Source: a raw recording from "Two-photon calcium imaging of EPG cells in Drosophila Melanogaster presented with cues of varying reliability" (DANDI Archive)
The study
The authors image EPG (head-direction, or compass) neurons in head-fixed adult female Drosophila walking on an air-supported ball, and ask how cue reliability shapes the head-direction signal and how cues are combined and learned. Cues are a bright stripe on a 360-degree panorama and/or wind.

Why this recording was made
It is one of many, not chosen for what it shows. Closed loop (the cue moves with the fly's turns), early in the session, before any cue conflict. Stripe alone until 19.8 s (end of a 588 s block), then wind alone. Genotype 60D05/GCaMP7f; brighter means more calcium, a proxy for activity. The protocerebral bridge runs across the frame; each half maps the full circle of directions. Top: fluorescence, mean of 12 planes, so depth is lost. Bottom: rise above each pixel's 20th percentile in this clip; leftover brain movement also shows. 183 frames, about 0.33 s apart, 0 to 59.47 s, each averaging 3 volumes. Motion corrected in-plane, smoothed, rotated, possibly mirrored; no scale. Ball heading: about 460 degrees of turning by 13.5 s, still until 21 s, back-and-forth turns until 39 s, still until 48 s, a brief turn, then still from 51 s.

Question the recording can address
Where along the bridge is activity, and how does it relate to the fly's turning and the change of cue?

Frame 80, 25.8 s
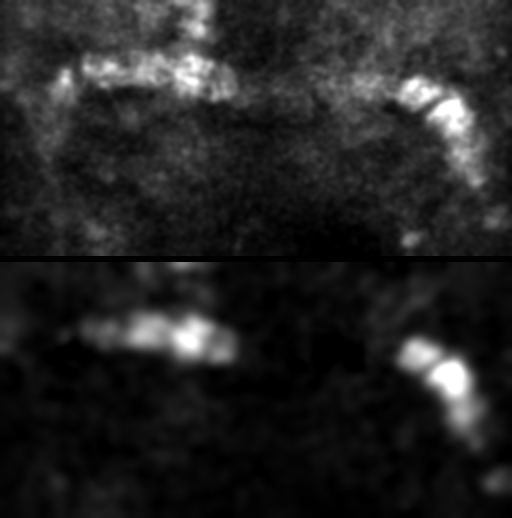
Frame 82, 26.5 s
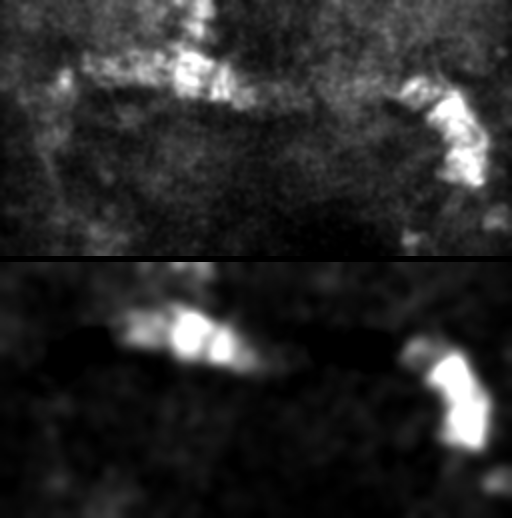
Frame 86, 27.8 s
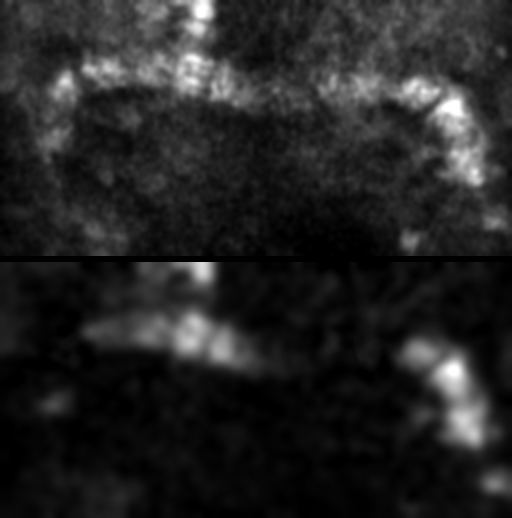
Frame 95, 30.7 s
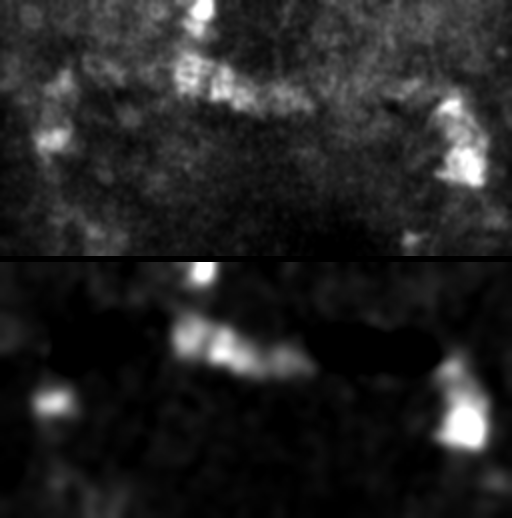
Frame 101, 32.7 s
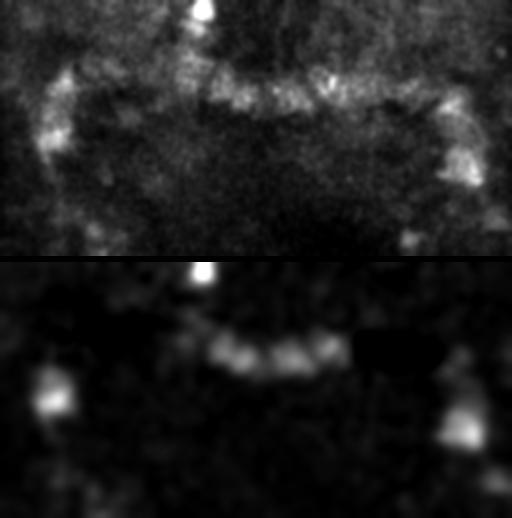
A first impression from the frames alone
Reactivated bump repeatedly lands at the same ring position despite different ball headings. Seen: the patterns at about 22 to 23.5, 49.0 and 59.5 s are nearly the same, and 13.7 and 38.9 s are close to them. Each of the first three follows brightening from a weak resting bump, and the bump arrives from different sides: in the original direction at 22 and 59 s, in the reversed direction at 49 s. From the reported turns, the ball differs by very roughly 90° between 22 and 49 s, and by about 180° between 22.5 s and the last reading at 58.5 s. Inference: the ring may have a preferred position, through uneven excitation or a learned or static bias, that draws a bump as it regains strength. A stable wind anchor would instead give different positions at different headings.

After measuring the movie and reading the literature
Fly compass reused one spot, probably by coincidence
In one fly the compass signal was at nearly the same place during three brightenings, but others took it elsewhere and two carried it out of that place, so a favoured spot is not shown, although one minute of recording cannot rule out a weak pull.

The deciding test could not be run. It needs many rest-to-walk events with heading at imaging rate; this clip has six or seven rapid onsets, and heading every 1.5 s up to 58.5 s.

The fly's compass is a ring of neurons whose patch of activity, the bump, should follow its turns. After the stripe gave way to wind, the first reader saw the bump brighten three times at one place and suspected a favoured position.

Seen: 3 of 3 named patterns match, at 99-112 degrees with correlations of 0.93-0.99. But 38.9 s does not match, and only the 22 s case is a sustained landing. The 59.5 s case has no heading, so different headings rest on one pair, 22.5 and 49 s, about 104 degrees apart.

Counting all brightenings, 3 of 6 or 4 of 7 rapid onsets fall within 15 degrees of the spot, but only 0 of 5 to 2 of 7 of the later peaks. At 26 and 51 s the bump leaves it. Landings are not concentrated overall (p 0.23-0.89). A local-cluster scan is mixed: p 0.02-0.05 in 5 of 6 settings with one amplitude measure, 0.13-0.33 in all 6 with the other. A fitted pull is negative, although 27 of 48 brightening frames step towards the spot. At rest the bump does not converge there. Universal attraction is unlikely; partial attraction is not excluded (power 0.61). In 0 of 5 other flies are landings concentrated, on few events.

My reading is coincidence. The offset between bump and ball was unstable, advancing 268 degrees from 22.5 to 49 s, mostly at 30-36 s; modulo a full turn this nearly cancels the heading difference. Larger turns moved the bump in the expected sense in 6 of 9 cases, but all turns in only 6 of 13, and positive turns in 1 of 6. The bump's move at 49 s opposes the sampled ball. So turning alone does not explain the landings, and the cause of the slip is untested.

Processing: averaging 12 planes could hide depth motion, and averaging three volumes could blur a fast passage into an intermediate position, which matters for the brief 49 s visit. Baseline subtraction could exaggerate pattern likeness. Neither easily makes both halves shift together, which they do. Excerpting one minute could well produce the repeat: three clustered of seven independent draws arise 24% of the time.

Noorman and colleagues compared stopping and restarting orientations in darkness and saw no stereotyped ones. The source passages read do not treat landing position. What remains new is only the wind setting, on one usable pair. One open detail: around the cue switch the bump moved about 50 degrees with a still ball and returned as walking resumed, once.

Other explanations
1. One strong preferred position, about 4%. Against: 26 and 51 s exits, no convergence at rest, no overall landing concentration (R 0.17-0.44, shift p 0.23-0.89). Universal attraction would be detected (simulated power 1.0).
2. Weak, partial or learned bias acting on some brightenings, about 10%. For: 3 of 6 or 4 of 7 rapid onsets near 105 deg, scan p 0.02-0.05 for one amplitude measure. Against: p 0.13-0.33 for the other, peak counts 0 of 5 to 2 of 7, pull term negative. Power for 70% attraction at n = 7 is only 0.61.
3. Bump returns to its own recent position after displacement (memory, not a favoured spot), about 8% as a full account of the 22 s event and none for the others. The bump went from 107 to 157 deg with a still ball around the cue switch and came back to 99 deg; both halves show it. One event.
4. Display, projection or anatomy artefact, about 3%; see the report.
5. Stable wind anchor from the start: rejected, as the offset changes within the wind block.

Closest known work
PMC11537979 (Noorman et al. 2024, opened): nearest. They compared bump orientation when flies stopped and when they walked again, in darkness, and found no apparent stereotyped orientations, with drift peaked at zero. Same: EPG bump, rest to walking, preferred-position question. Differs: ellipsoid body, darkness, several flies. Left as new here: only the wind-onset setting, with one usable event pair, which is not enough to contradict or extend it.
PMC9286743 (opened): model in which asymmetric connectivity and noise make the bump drift, and small networks give discrete attractors; no landing data.
PMC5440168 (opened): bump amplitude varies with angular velocity; heading tracked in darkness with drift.
PMC12321575 (source, opened): offset, remapping, slow growth of accuracy with a new cue.
PMC10060160 (abstract only): mouse head-direction drift and reorientation.

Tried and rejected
Overall concentration of landings, two amplitude measures: none. Local-cluster scan: mixed, reported above. Per-frame pull model with the centre scanned round the ring: pull at 105 deg negative; the largest positive value is at 210 deg, not interpreted. Ball-bump lag scan, 0-1.2 s: does not rescue positive turns. Interpolated fixed-offset prediction: fails in this fly, works in fly 60 (offset R 0.99), so the measure can detect heading-locked landing. Could not be run: heading after 58.5 s, sub-1.5 s heading, the rest of the session, darkness.

